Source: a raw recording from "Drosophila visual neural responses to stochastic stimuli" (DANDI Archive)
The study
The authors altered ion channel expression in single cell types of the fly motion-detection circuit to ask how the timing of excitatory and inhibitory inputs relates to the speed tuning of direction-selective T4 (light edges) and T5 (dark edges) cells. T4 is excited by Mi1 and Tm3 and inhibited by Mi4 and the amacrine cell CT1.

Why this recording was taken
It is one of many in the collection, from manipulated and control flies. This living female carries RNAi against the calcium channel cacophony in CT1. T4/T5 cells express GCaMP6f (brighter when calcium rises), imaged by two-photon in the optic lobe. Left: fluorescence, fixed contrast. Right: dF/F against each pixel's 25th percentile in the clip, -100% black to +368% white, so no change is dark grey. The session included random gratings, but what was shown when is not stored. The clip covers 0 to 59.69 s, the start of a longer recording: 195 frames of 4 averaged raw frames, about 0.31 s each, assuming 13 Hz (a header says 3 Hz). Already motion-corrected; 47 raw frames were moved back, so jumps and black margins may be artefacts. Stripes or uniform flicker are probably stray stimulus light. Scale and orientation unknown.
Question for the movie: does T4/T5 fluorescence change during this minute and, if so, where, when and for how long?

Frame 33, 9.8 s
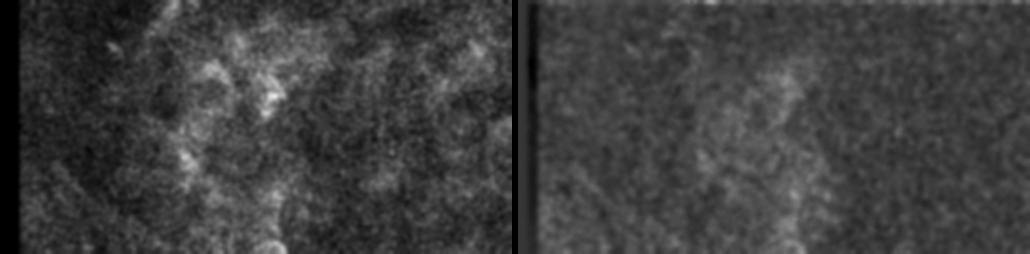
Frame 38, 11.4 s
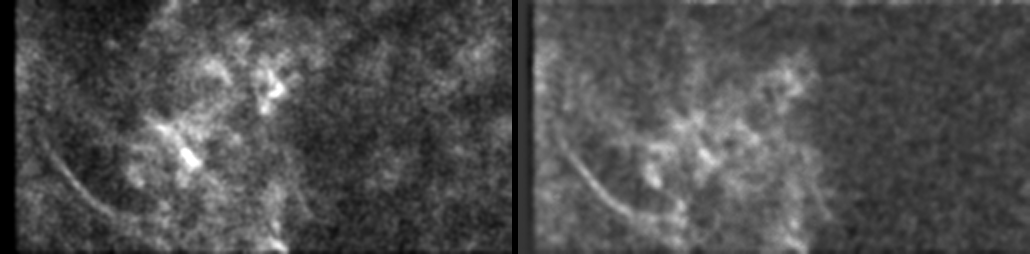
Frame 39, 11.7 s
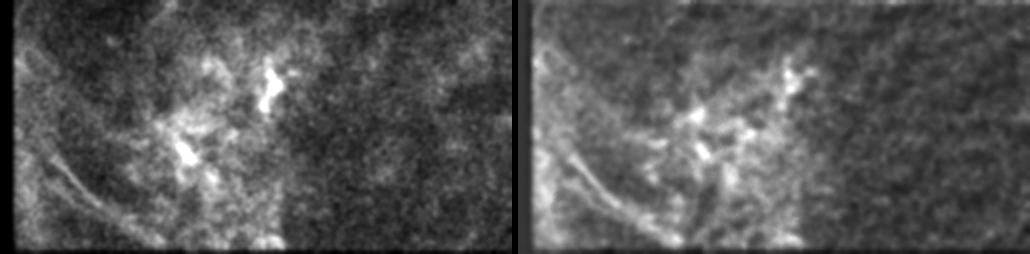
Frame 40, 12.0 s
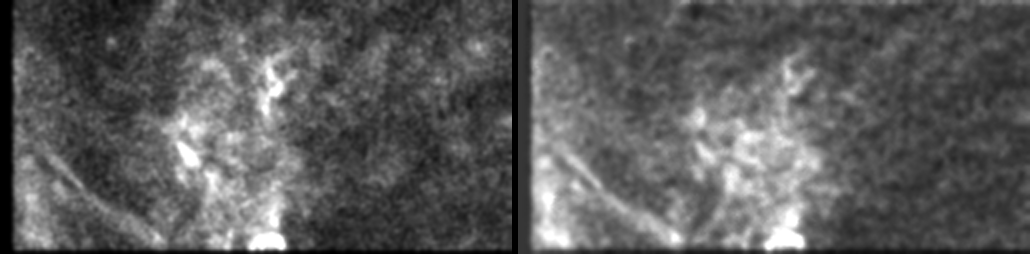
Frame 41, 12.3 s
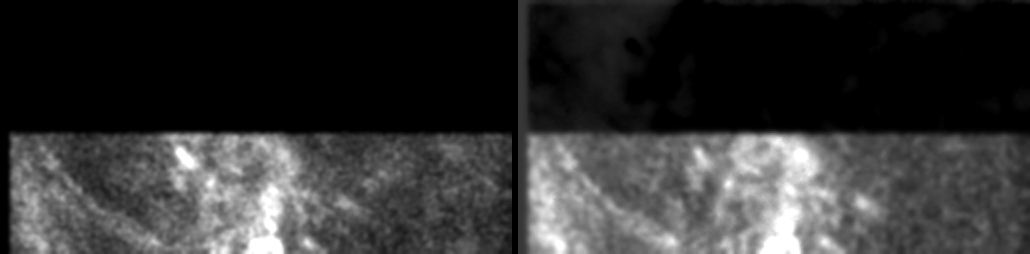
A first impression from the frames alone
Two separated T4/T5 regions rise together in both wave directions, so the plane may contain two visual maps. At 9.8-10.2 s the dim corner tissue begins to rise with the central strip. At 33.8-34.2 s, with the wave coming from the opposite side, the corner is again bright together with the lower strip while the tissue between them is still dim. A single front crossing one retinotopic sheet should light the gap before the corner. The two regions may represent the same visual location in two compartments, such as terminals and dendrites or two neuropils, with the long processes as fibres near one of them. The identity of the compartments is a guess.

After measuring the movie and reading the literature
Two brain maps appear to track one stimulus
In five of five flies with the tissue in view, two waves of calcium activity cross separate pieces of labelled tissue at the same time and both reverse on a second sweep, as expected if the image cuts both the input branches and the output endings of the same motion-sensing cells.

What could not be tested comes first. The stimulus is not stored, so receptive fields and edge polarity are unknown, and there is no z-stack, so compartments are inferred.

T4 cells have dendrites in medulla layer 10 and endings in the lobula plate; T5 dendrites are in the lobula, with endings also in the lobula plate (PMC6797552). Each neuropil repeats the visual map. A plane crossing both ends should show one stimulus as two travelling waves.

The second wave (frames 107-116) fits. At frame 112 the lower strip is at 99% of its peak and the corner at 84%, with tissue between at 22-57%; half-rise times put strip and corner ahead of every gap region. The moment at 9.8-10.2 s does not: the whole left half rises in proportion, shortly after a lateral shift. The real first wave, frames 37-45, is the mirror image.

The latency maps give the test the reader asked for. The left band has its own gradient and reverses it between sweeps in 5 of 5 flies with the band in view: 10 of 10 slopes have the expected sign, 8 of 10 with p<0.05. The left end of the sheet is first in one sweep and last in the other relative to both band and mid-sheet in 10 of 10 fly-sweeps; the gap itself in 9 of 10. Averaging four raw frames blurs time but cannot produce an order that reverses.

A turning point alone would also suit one folded sheet. Selectivity argues against that. The sheet shows four sweeps, two in each direction. The band answers sweeps A and C strongly and B and D weakly, in 5 of 5 flies (net ratio -0.23 to 0.10), whereas the sheet ratio is 0.46 to 0.87 in four flies. In the main fly the sheet is also weak in B and D (0.13), and some band blocks do respond to B or D, as many as 58 of 76 in one control. So the band is biased, not blind. A and C being light edges, and the band being T4 dendrites, is inference made after seeing the traces.

Scatter fails on timing and amplitude, and motion fails on registration for wave 2. Two edges on one map is unlikely but not fully excluded.

The interpretation is supported, but the arrangement is known: the nearest paper I opened, PMC6797552, describes T4 fibres joining matched maps. What is left is a live view of it. I found no printed latency map of both compartments, and could not open the source paper. The pattern occurs in RNAi and control flies alike.

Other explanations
1. One folded sheet cut twice. Mirrored latency at a turning point is just what a fold predicts, so timing alone does not exclude it. It also predicts the same selectivity in both arms; they differ clearly in 4 of 5 flies, but hardly in the main fly. About 6%.
2. Two stimulus edges crossing one map. Predicts repeated fronts within the sheet; in the main movie each sheet strip has one dominant peak per sweep. Some sheets in other flies have extra peaks, so it is not fully excluded without the stimulus. About 3%.
3. Scattered or stray light in the corner. Predicts one common timing along the band; the band has an ordered, reversing delay and equal absolute dF. About 1%.
4. Motion artefact. Possible around frames 22-30; not for frames 108-112 (shift 1 px or less). Below 1% for wave 2.
5. Within two maps: the band is lobula (T5 dendrites), with polarity reversed. Only the stimulus record excludes it. About 10%.

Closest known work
Nearest, opened: PMC6797552 (passages), EM of the second optic chiasm. Same: T4 dendrites in M10, endings in the lobula plate, parallel fibres that keep the visual map. Differs: anatomy, no activity. Left as new: only a live view of the known arrangement, with both compartments active together.
PMC7069908 (passages), review: T4 from medulla layer 10, T5 from lobula; CT1 shows ON retinotopic responses in medulla and OFF in lobula. Differs: no joint T4/T5 waves in the passages read.
PMC8769539 (passages): GCaMP6f in T4/T5 endings, ON and OFF edges, retinotopic lobula plate maps. Differs: endings only in the passages read.
PMC5047565 (passages): response maps of T4/T5 endings to gratings. Differs: endings only, no latency maps.
PMC8371135, PMC5582866: search results only, not opened.

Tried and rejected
Frames 33-34 as evidence: rejected. Scatter and motion as the source of the second-wave corner signal: rejected. A CacRNAi-specific effect: not supported. 'Band blind to B and D': withdrawn, weak responses exist. Upper region as a dark-edge-only lobula map: not supported (index 0.39-0.75). Weak fits: rec_15982768 sweep C (-6.46 by peak, -8.11 by half-rise; p=0.056, 0.069) is driven by one segment; rec_15983393 gives p=0.064 in A by peak and 0.054 in C by half-rise, its lower band being two-step in C. In rec_15982247 the leftmost sheet strips are out of order in C (113.1, 112.8, 113.6), and in rec_15983393, rec_15982768 and rec_15982835 the far-right strips do not follow the front. At whole-frame resolution gap and band peak together in two flies in C.

